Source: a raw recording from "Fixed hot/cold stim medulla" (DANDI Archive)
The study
The authors image calcium by two-photon microscopy in live larval zebrafish while the water flowing past is warmed and cooled, to ask how neurons of the medulla represent hot and cold.

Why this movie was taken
It is one of many optical planes, recorded one after another, each during its own run of the same temperature sequence; it was not chosen for what it shows. Fish 73, 6 days post fertilisation, nac -/-; Elavl3-H2B:GCaMP6s; plane index 9, aimed at the medulla (hindbrain), though neighbouring regions may be in view. H2B:GCaMP6s lies in neuronal nuclei; each small spot is a nucleus, brighter when its neuron is active. One grey panel, 0.893 µm pixels, 171 frames, 0-1068 s. Approximate water temperature: 24.9 °C at start; cools to 20.4 (37-83 s); warms to 24.2 (by 112 s), 28.5 (140-166 s) and 31.9 (201-226 s); near 31.3 to 312 s; cools to 20.7 (by 422 s), drifts to 19.2 (503 s); warms to 23.9 (549 s) and, from 632 s, 30.2 (668 s); cools from 743 s to 26.1 (814 s), and from 877 s to 20.4 (925 s); warms from 974 s to 26.5 (1014 s); dips to 25.8 (1055 s); ends at 27.6. Each frame averages 15 raw frames (6.3 s), hiding faster events; smoothed, fixed contrast, no motion or bleaching correction. Speckle is photon noise; focus may drift; orientation may be rotated or mirrored.

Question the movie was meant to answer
Does nuclear calcium fluorescence in this plane change with water temperature, and if so where and when?

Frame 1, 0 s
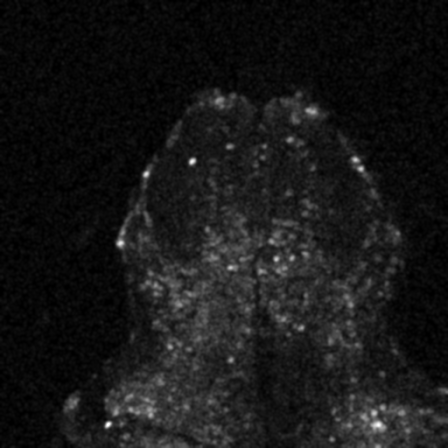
The larval hindbrain helps turn skin temperature into swimming decisions. From other work in larval zebrafish, trigeminal and other somatosensory neurons detect warming and cooling, and hindbrain neurons convert their input into signals for absolute temperature, for its rate of change, or for motor output. This experiment warms and cools the water past one fish to ask which neurons in this plane follow hot, cold or the transitions between them. Heating and cooling recur, so a true thermal response should repeat; a cell that fires once may instead follow spontaneous activity or movement.

Neurons pack densely across the central and broader parts of the plane, on both sides of a dark midline cleft. Two large, nearly nucleus-free zones flank midline cell columns in the tapering end and are probably neuropil, where axons and dendrites meet, bordered by a thin rim of scattered nuclei. That layout fits medulla, but the exact regions remain uncertain.

At about 24.9 °C, before cooling begins, most nuclei carry dim H2B:GCaMP6s signal and a scattered minority are bright. This is the baseline: one frame cannot separate active neurons from cells that simply express more indicator. Because nuclear calcium rises and falls slowly, it will report sustained activity better than individual spikes.

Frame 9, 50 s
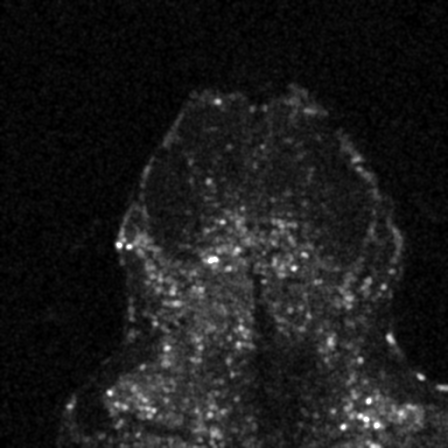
Little here can yet be credited to cold. Most of the change comes in the first 25 s, before cooling begins at about 37 s, and it looks mainly like different tissue coming into focus: the midline notch at the tip closes, the tissue outline shifts, and an isolated bright nucleus in one neuropil zone vanishes as other nuclei appear. The 0 s frame is therefore a poor baseline; about 25-31 s is better.

A close pair of nuclei beside the midline, at the edge of the neuropil, is faint at 6 s, bright by 19 s and still bright at 50 s. Sustained spontaneous firing, or arousal by the scanning laser, could load these nuclei with calcium, but refocusing alone could also reveal them.

Since cooling began, that pattern has largely held. A few nuclei in the columns beside the midline cleft are somewhat brighter, but several were emerging before 37 s. With only about 13 s of cooling and slow nuclear calcium, a cold response remains untested.

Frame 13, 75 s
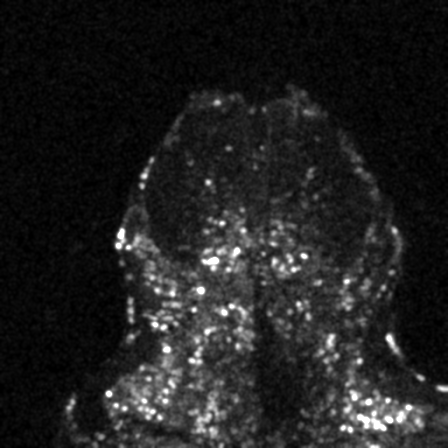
Calcium is now building in many hindbrain neurons as the water cools toward 20.4 °C, the first candidate cold response in this plane. Nuclei brighten in the columns on both sides of the midline, in lateral groups and in the two broad clusters at the wide end of the tissue. One nucleus lateral to the midline is already bright by 57 s and stays so; most others climb between 63 and 75 s. Such staggered rises could reflect different cooling thresholds or relay through successive neurons, although slow nuclear calcium blurs their order.

The response is selective, as neighbouring nuclei stay dim, so a general effect of cold on the indicator is unlikely to be the main cause. The tissue outline holds better than before 25 s, but edge spots also brighten and some nuclei look sharper, so refocusing may contribute. Arousal or attempted swimming could also recruit these cells. Because temperature is both low and falling, absolute cold and cooling rate cannot yet be separated; the coming rewarming should help.

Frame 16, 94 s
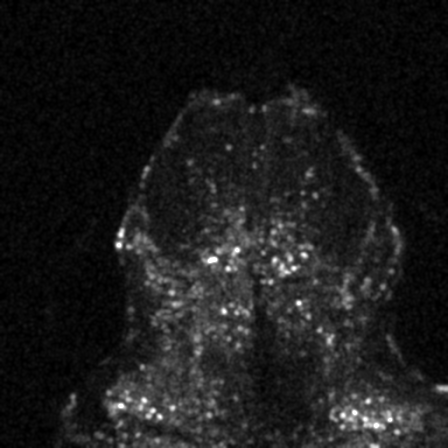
The cold-recruited neurons are falling quiet as rewarming begins. Most nuclei stay bright at 82 s, then fade between 88 and 94 s; the bright lateral nucleus is nearly lost by 94 s and many of its neighbours in the same half of the hindbrain dim with it. The water is still near 22 °C, well below baseline and about as cold as when many of these cells were brightening, so the fall fits neurons driven by active cooling, or adapting to cold, better than cells holding a steady absolute-cold signal.

Most nuclei dim in place rather than being replaced: the layout at 94 s still largely matches that at 82 s and the tissue outline keeps its width, so loss of calcium is the main likely explanation. A nucleus within the neuropil vanishes by 82 s as others appear, so a small change in depth may add to it. Spots along the tissue edge fade too, but they cannot be assumed to be passive landmarks: spots along the same margin also brighten on cooling in neighbouring planes and in another fish.

The midline columns beside the neuropil hold their signal better, and on one side several nuclei brighten by 82-88 s. These are stronger candidates for activity outlasting cooling, although the bright pair there predates it.

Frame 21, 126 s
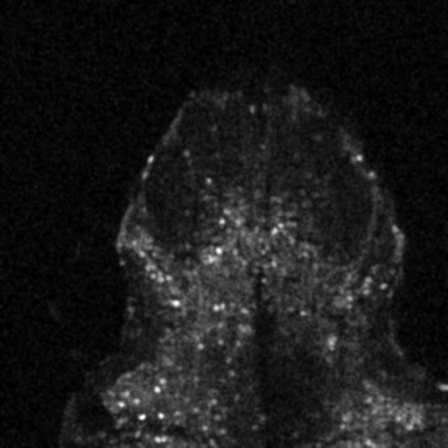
The cold-associated signal keeps running down as the water rewarms and then holds near 24.4 °C, and the midline nuclei beside the neuropil now fade too. On one side a compact group dims from 94 s and is mostly lost by 113 s; on the other the bright pair weakens while an adjacent nucleus stands out by 119 s. Their signal therefore outlasted cooling only briefly. Slow calcium clearance after cold-driven firing would fit, but from here the tissue also shifts: nuclei scattered in the neuropil disappear, the neuropil border becomes clearer and the tapering end widens by about 3%, so the plane is probably drifting in depth into other cells.

A few cells are candidates for warming responses. In the lateral string on one side, one nucleus brightens by 113 s and stays bright. In the broad cluster on that side a few separate nuclei stand out while their neighbours dim: two are brightest at 100-107 s, during fast warming, and others emerge by 119-126 s, while the opposite cluster loses its bright nuclei. The water has been nearly steady since about 112 s and is still slightly below its starting temperature, so the later ones may reflect spontaneous firing or refocusing rather than warming.

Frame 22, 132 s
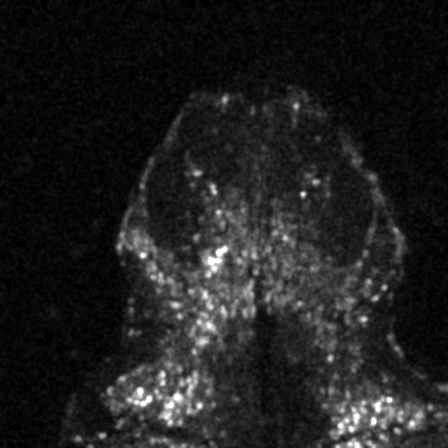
The brain has probably moved within about 6 s, bringing different neurons into view, while the water is steady near 24.4 °C. Both broad clusters fill with bright nuclei, new nuclei appear at matching places in the two neuropil zones, and the scattered nuclei flanking the midline cleft give way to a wide, nearly nucleus-free area. Calcium could light up cells this fast, but it would not redraw tissue boundaries. Nuclei beside the cleft look drawn out along the body axis, as expected if the brain moved during the frame, while the outer outline barely shifts, so much of the displacement is probably in depth.

Because fast warming ended about 20 s earlier and the next heating has not begun, a spontaneous swim attempt or struggle is a likelier cause than heat; two neighbouring planes of this fish, run through the same temperature sequence, show no such jump here. Firing linked to that movement may be superimposed, especially in the broad clusters, where the number of bright nuclei roughly doubles or triples. The compact group beside the midline, already bright at 126 s on one side, intensifies too, although refocusing could do the same. The 126 s warming candidates now look weaker: the lateral-string nucleus dims, and those in the broad cluster can no longer be followed reliably.

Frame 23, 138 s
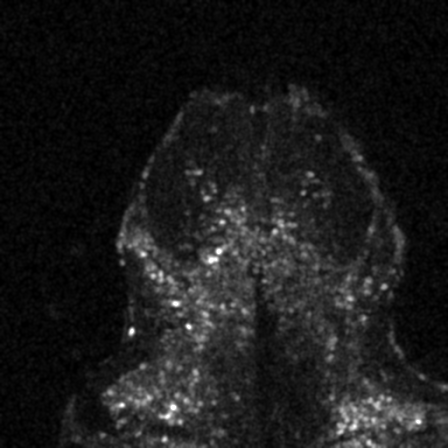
The brain is probably settling back after the 132 s jump, and with the water still steady near 24.4 °C this interval does not test warming. Dim nuclei reappear beside the midline cleft, and spots at the tissue tip fade with them, as expected if the plane is returning toward its earlier position. Nuclei at matching places in both neuropil zones remain, so the return is incomplete.

Both broad clusters dim, but only partly, losing about a quarter of their bright nuclei. Refocusing could explain that, and so could the first part of calcium clearance after a brief, movement-linked discharge; nuclear calcium need not clear completely for so modest a fall.

The compact group beside the midline shrinks to a few bright nuclei as its lower members dim. Two separate nuclei lateral to the midline on that side stand out more against dimmer neighbours. One was already visible at 132 s, and both need to repeat in later heating before warming can be credited. An elongated spot on the tissue edge flashes bright in this one frame; its identity is unknown.

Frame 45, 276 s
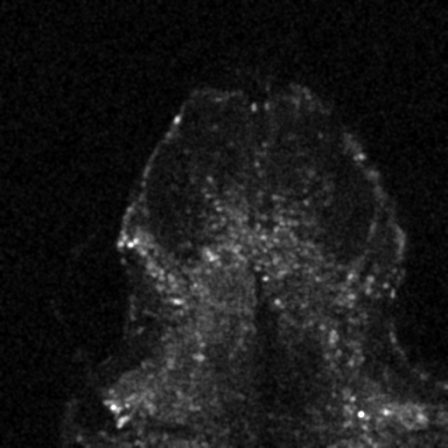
Hot water is not recruiting a broad, lasting population response here. By 163 s, as the water reaches about 28 °C, the broad clusters, the compact midline group and the neuropil nuclei have mostly dimmed, and they do not recover together at 31-32 °C. Falling activity could contribute, but the joint loss of neuropil nuclei also fits the brain returning to its position before the 132 s jump.

Of the two lateral candidates from 138 s, one is gone by 163 s and the other persists at similar brightness through further warming and the plateau, so neither now supports a warming response.

Smaller groups behave differently. A short row beside the midline cleft is visible from 163 to 232 s and lost by 251 s, while the water is steady near 31.8 °C. Neurons that follow warming and then adapt could do this, but a group of spots at the tissue edge starts to brighten over the same half minute, so a slow drift in depth is at least as likely. Across the cleft, a nucleus emerges by 207 s and is brighter at 276 s, a tentative sustained-heat candidate with the same caveat. In the broad cluster on that side, one nucleus is bright at 207 s, dim at 232 s and bright again by 245-251 s; with the water nearly steady, this suggests intermittent firing rather than a steady heat signal.

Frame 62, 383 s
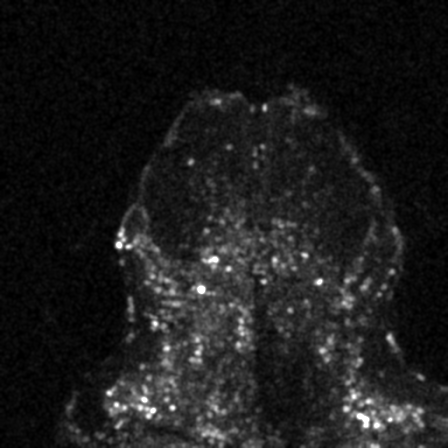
Cooling is again recruiting hindbrain neurons, the strongest evidence so far for a thermal response. The population stays quiet through the end of the hot plateau and the first 20-30 s of cooling. By 346 s one nucleus in a broad cluster and one lateral to the midline stand out; by 352 s a second, very bright lateral nucleus has switched on across the cleft, a midline column follows by 364 s, then many more nuclei brighten in both clusters and the lateral groups by 383 s.

This repeats the 57-75 s response, and the two lateral nuclei can be matched: both also rose early in the first cooling. There they switched on near 23 °C, here near 28 °C, so those two follow falling temperature rather than one absolute threshold. The wider rise comes at about 24-26 °C, temperatures at which the population stayed dim when the water was steady, which also favours falling temperature. Relief from heat, or arousal, remains possible.

Refocusing contributes between 339 and 352 s: a string of neuropil nuclei swaps out and the second lateral nucleus appears in the same step. After that the same nuclei climb gradually in place, recruitment is staggered and immediate neighbours stay dim, so calcium explains the larger rise. A nucleus beside the cleft, bright in the heat, is lost by 364 s, which could mean declining heat drive or simply that shift.

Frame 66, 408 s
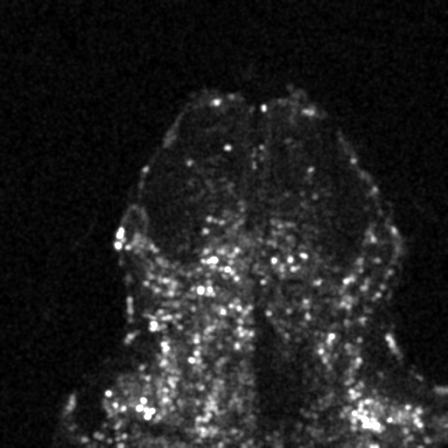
Cooling is now recruiting a second, larger set of hindbrain neurons on top of the early responders. The very bright lateral nucleus and the pair beside the neuropil hold their signal, while immediate neighbours stay dim until about 396 s, then brighten by 402-408 s. Nuclei in the midline column, the lateral strings and a short row across the cleft climb too. Gradual gains in cells that keep their positions, with a steadier outline than in earlier jumps, fit accumulating nuclear calcium, although brightening edge spots and a neuropil nucleus leave some refocusing possible.

This late wave comes at roughly 22-23 °C, close to where the 75 s rise occurred, so my 383 s preference for falling temperature over absolute cold should apply only to the earliest cells; the later ones may have a colder threshold, or simply integrate slowly. One early nucleus, lateral across the cleft, dims from 396 s as others rise, probably a transient response to cooling onset or heat relief, if it has not left focus. The coming cold hold should separate these.

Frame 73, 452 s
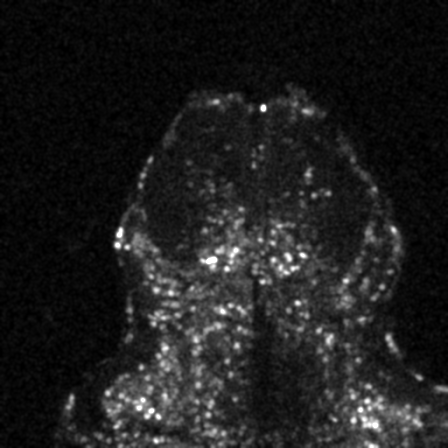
Now that the water has stopped cooling quickly and sits near 20 °C, the cold-recruited neurons appear to separate into transient and sustained groups. A very bright nucleus lateral to the midline fades from 421 s and is nearly lost by 440 s, while another, farther lateral, dims more gradually. Because the water stays cold, their fall fits neurons driven by cooling rate, or adapting to cold, better than a steady absolute-cold signal.

The paired midline groups beside the neuropil behave differently. One keeps its brightest nuclei, and across the midline the other gains several neighbours by 440 s and holds them to 452 s. They also outlasted the lateral cells at 94 s, so they are the better candidates for sustained cold signalling, or for slow integration of it.

Refocusing remains a serious alternative: bright nuclei fade in one neuropil zone as others emerge in the opposite one, and the cleft narrows. The abrupt lateral loss and the added midline nuclei could therefore partly reflect a tilt in depth.

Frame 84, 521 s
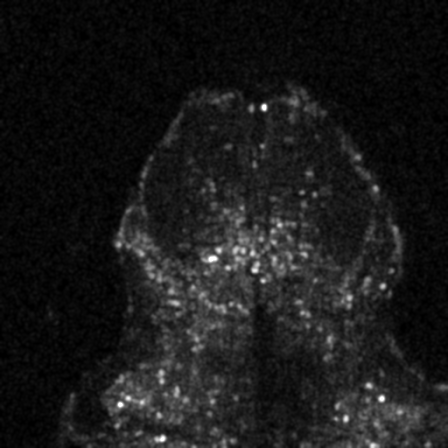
The midline neurons beside the neuropil keep much of their calcium signal through the cold hold, strengthening the 452 s case for sustained cold signalling, while other cold-recruited cells run down. Near 500 s a typical midline nucleus still holds about three-quarters of its cooling gain, against about a third in the broad clusters, and much of the column signal along the cleft falls by 490 s, although the water drifts even colder, toward 19 °C. Adaptation, or drive by cooling rate, would explain those losses.

The brain is moving too: a nucleus at the head of the cleft brightens at 490 s, dims by 496 s and is bright again from 509 s, with neighbours changing alongside it, too abruptly for slow nuclear calcium alone.

As rewarming begins, the midline group on one side loses most of its bright nuclei by 521 s, while the bright pair across from it persists. The water is still only about 21 °C, so loss of cold drive would have to come from the change of direction, not from leaving the cold range; a shift in depth may add to it. The pair was already bright before the first cooling, so it is not clearly cold-specific. Against this decline, a few isolated nuclei brighten in both broad clusters. One was already bright at 490 s; the others could be warming responders or newly focused cells.

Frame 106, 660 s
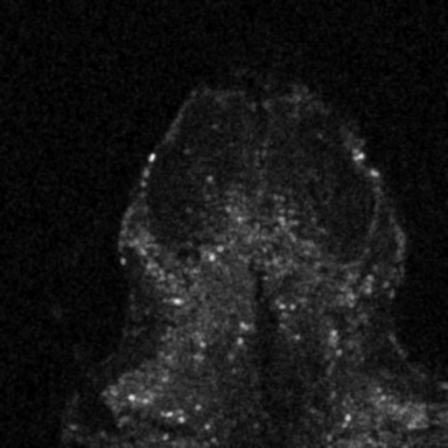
Most cold-recruited neurons fall quiet on rewarming, but as the water climbs through about 22-23 °C the broad clusters briefly light up. From 528 to 540 s a small set of nuclei that stayed dim through the cold brightens strongly, mainly in one cluster and in a few cells of the other, while neighbouring cold-recruited nuclei fade; most run down by 553-565 s. They are the best candidates yet for neurons driven by warming or by the end of cold. The brain also moves around 540-546 s, with the edge of the cleft redrawn and a curved row of nuclei lost, so part of the picture is refocusing.

The midline population beside the neuropil loses most of its bright nuclei by 547 s, as expected if cold drive had ended. At least one nucleus of the bright midline pair persists near 24 °C and into heating, so the case for sustained cold signalling does not hold for that pair.

Fast heating toward 30 °C again brings no broad response. Beside the cleft, two nuclei emerge by 565 s and remain through 660 s, so they precede fast heating. Across it, two nuclei are clearer at 660 s. Both sets sit where nuclei were visible at 163-232 s, so they may be warm-favouring cells, or cells that come into focus whenever the tissue is warm. The cluster on that side brightens from 616 to 635 s but dims by 660 s; because this starts before heating, spontaneous firing or refocusing explains it better than warmth.

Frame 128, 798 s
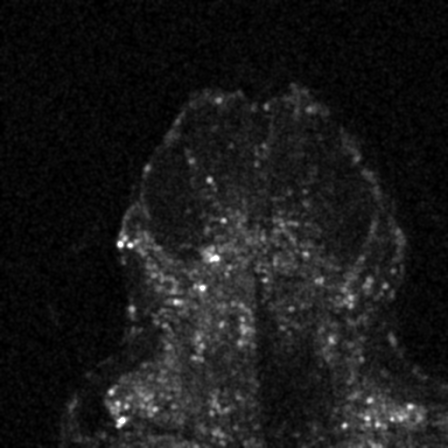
Cooling again recruits hindbrain neurons, but this rise is modest, after another heat hold with no broad response. About 30 s after cooling begins, near 29 °C, the two lateral nuclei on opposite sides of the cleft switch on together by 779 s. They are the same two that led the 352 s response and also rose in the first cooling, so their drive by falling temperature or relief from heat is now repeatable. The midline pair beside the neuropil weakens early in the heat and is bright again by 773 s.

By 798 s some nuclei in both broad clusters and in the column beside the cleft follow, yet the average gain of the cold-recruited nuclei is only about one-fifth of that at 408 s. The water is still near 27 °C and is cooling at about two-thirds of the earlier rate. That small response fits a threshold near 25 °C or below for most cells better than a pure rate signal, although the gentler rate may contribute.

The two nuclei beside the cleft persist to 729 s and are largely lost by 754 s. This repeats their loss at 232-251 s, again well into a hot plateau and alongside brightening spots at the tissue edge, so a recurring drift in depth is likelier than heat drive ending. The warming candidates across the cleft weaken during the hold. A neuropil row appears at 798 s, so refocusing still contributes.

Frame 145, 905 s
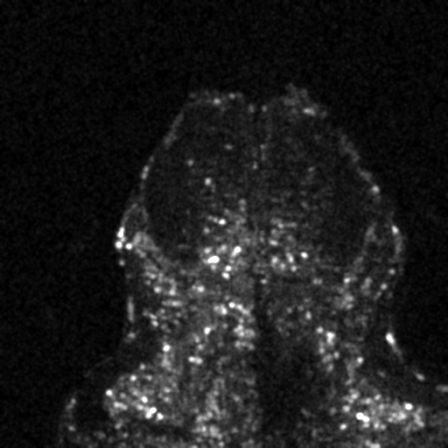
A second cooling step now drives the strongest recruitment since the 408 s wave. Before it, while the water drifts slowly from 26 to 24.5 °C, the cold-recruited nuclei hold only a weak, nearly level signal. At 829 s the brain appears to move within one frame, blurring the nuclei beside the cleft; by 835 s both broad clusters have more bright nuclei, up roughly one and a half- to twofold, and they run down by 854-860 s. That sequence fits a swim attempt or spontaneous discharge with slow calcium clearance better than a response to this gentle cooling.

Modest gains appear by 886 s. By 905 s, near 22 °C, the midline groups on both sides, the arc of nuclei beside the cleft, the lateral strings and both clusters brighten together. Most keep their positions, favouring calcium entry. This is the third strong wave near this temperature. The step cools only about a third faster than the one from 743 s, yet by 905 s it has already added more signal than that one did, so how cold the water gets matters for most cells, not rate alone.

The two lateral nuclei behave differently: active during the first step, irregular through the slow drift and bright again by 879 s, as cooling-rate cells might be. One of them weakens again by 905 s while the population is still rising.

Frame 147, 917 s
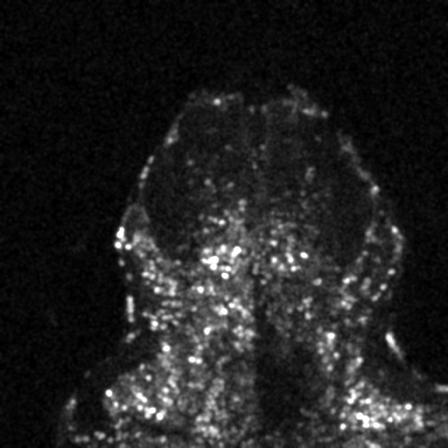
Cold recruitment is still widening as the water falls through about 22-21 °C. By 911 s, the broad cluster on the edge-spot side gains bright nuclei, and the midline group opposite begins to fill in around its persistent bright members. By 917 s more of its neighbours brighten, and so do the lateral strings and the tissue between the midline and lateral groups; this is the largest single-frame gain of the whole step. Nuclei mostly keep their places through it, so continued calcium loading by cold-driven neurons, either from falling temperature or from a colder threshold, is the main likely cause.

The arc beside the cleft keeps its signal, with only slight dips in a few nuclei by 917 s, so it gives no sign of adapting while cooling continues. A neuropil nucleus fades as another spot emerges in the opposite zone, so a small shift in depth may add to the late gains. The coming end of fast cooling will test which cells need falling temperature.

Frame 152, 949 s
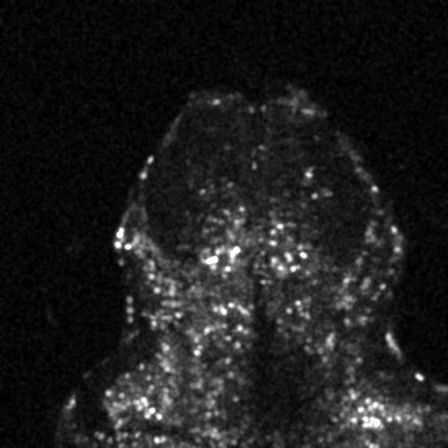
The end of fast cooling, near 925 s, again separates the cold-recruited neurons. The wide response holds to about 930 s, then begins to fall across the clusters, the lateral groups and much of the column signal while the water stays near 20 °C. That timing fits cells driven by falling temperature, or adapting to cold. The midline groups beside the neuropil largely keep their calcium, repeating the division seen at 452 s: one retains its brightest nuclei while losing a few neighbours, and the group opposite holds, with nuclei on its neuropil side brighter. The arc beside the cleft holds with them. Sustained cold drive or slow integration remains plausible there, apart from the already non-specific bright pair.

The very bright nucleus lateral to the midline drops out between 930 and 936 s. The same nucleus faded at 427-440 s, also within about 20 s of the end of fast cooling, so its loss at the same phase twice supports a neuron that needs falling temperature. Some refocusing continues, since neuropil nuclei on one side stay brighter from 924 s onward.

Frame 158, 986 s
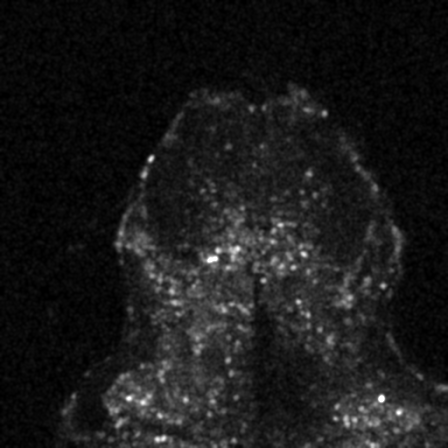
The cold-recruited neurons split further during the hold near 20-19 °C, then lose much of their signal soon after rewarming begins at about 974 s. The broad cluster on the edge-spot side runs down by 961 s, as expected of cells that adapt or need falling temperature. Both midline groups beside the neuropil, and most of the arc beside the cleft, hold to 974 s, nearly 50 s after fast cooling ended, so the arc joins the candidates for sustained cold signalling or slow calcium clearance.

By 986 s the arc, lateral strings and many midline nuclei have dimmed, mostly within the last frame, although the water has only returned to about 20 °C. That is colder than the temperature at which these cells were recruited, so a fixed cold threshold cannot explain the fall; sensitivity to the direction of change can. New small nuclei appear around the midline, as in earlier rewarmings, so movement in depth may sharpen the loss. The non-specific bright pair persists.

One nucleus in the edge-spot-side cluster stands out by 980 s and is brighter at 986 s while its neighbours stay dim. It matches a nucleus that was brightest at 515-528 s, in the previous rewarming, but it was partly bright in the cold both times, so it is only a tentative warming responder.

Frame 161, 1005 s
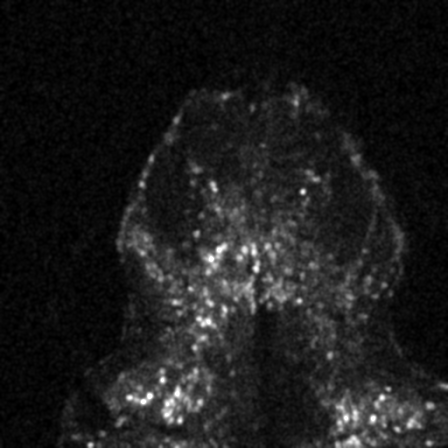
Rewarming quiets the cold-recruited neurons while a small set of cluster neurons turns on, then the brain probably jumps again. Through 999 s the midline groups, including the longer-lasting cold candidates, keep fading as the water warms, which fits lost cold drive and slow calcium clearance. Even the non-specific bright pair shrinks.

Against that decline, several nuclei in both broad clusters brighten by 993 s and hold to 999 s. They sit at the same places as those that brightened at 528-540 s, again as the water climbs through about 22-23 °C, and most were dim in the cold and in the heat. This repeat makes them the best candidates for a response to warming or to the end of cold, although the brain may also pass through the same depth at the same phase.

At 1005 s, near 24 °C, both clusters fill further, nuclei appear in both neuropil zones, and a wide nucleus-poor area flanks the cleft. The picture resembles both the 132 s jump, which came while the water was steady, and the milder change at 540 s, which came during warming. Fast warming is therefore not needed for it; swim attempts are a more general explanation, with movement-linked firing possibly superimposed.

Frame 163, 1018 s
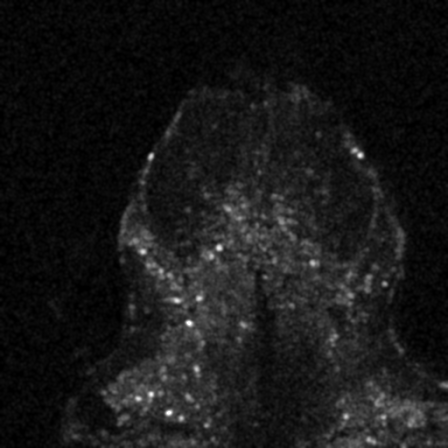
The brain is probably relaxing back after the 1005 s jump, just as warming slows near 26 °C, so this interval gives no sign of a broad warming response. Both broad clusters dim in steps through 1011 and 1018 s, to about half or less of their bright nuclei, the neuropil nuclei fade together, and two dim nuclei appear beside the cleft. The swapping of cells favours refocusing, while the stepwise decline over about 12 s also fits calcium clearing after a brief discharge. The sequence resembles the recovery after 132 s, which took about as long, so a brief movement followed by settling explains both.

Two nuclei of the compact midline group keep their places while their neighbours disappear; one then dims, so neither gains calcium with warming. A nucleus across the midline and a very bright lateral one emerge by 1011 s and persist. They resemble the isolated lateral cells at 138 s, but I cannot match them individually; their sudden appearance fits newly focused cells at least as well as warming-driven neurons.

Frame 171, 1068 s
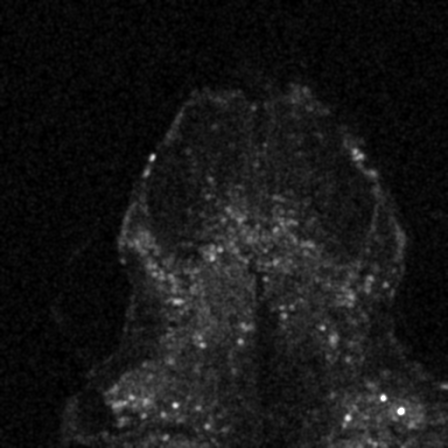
After the jump, small groups of hindbrain neurons follow even the slight cooling to 25.8 °C: the overall signal rises by about 8% to 1049 s and falls again as the water warms to 27.6 °C. Nuclei at the lateral rim of one broad cluster brighten by 1043-1049 s and fade by 1062-1068 s, while the compact midline group partly refills by 1049-1062 s. Separate recordings of three neighbouring planes of this fish show the same small rise at this time, so weak cooling drive is likelier than spontaneous firing or drift.

The very bright lateral nucleus from 1018 s dims within 6 s and is lost by 1037 s, so it was probably only passing through focus and does not support warming. In the opposite cluster, one nucleus is very bright at 1062 s and is joined by a second at 1068 s. They are late warming candidates that the recording ends too soon to test.

Across the movie, recurring recruitment during cooling is the best-supported thermal response, with midline groups often outlasting others. Hot plateaus never produced a counterpart; only a few cluster nuclei brightened in both rewarmings from deep cold, at matching places. Movement in depth leaves their tuning less certain.

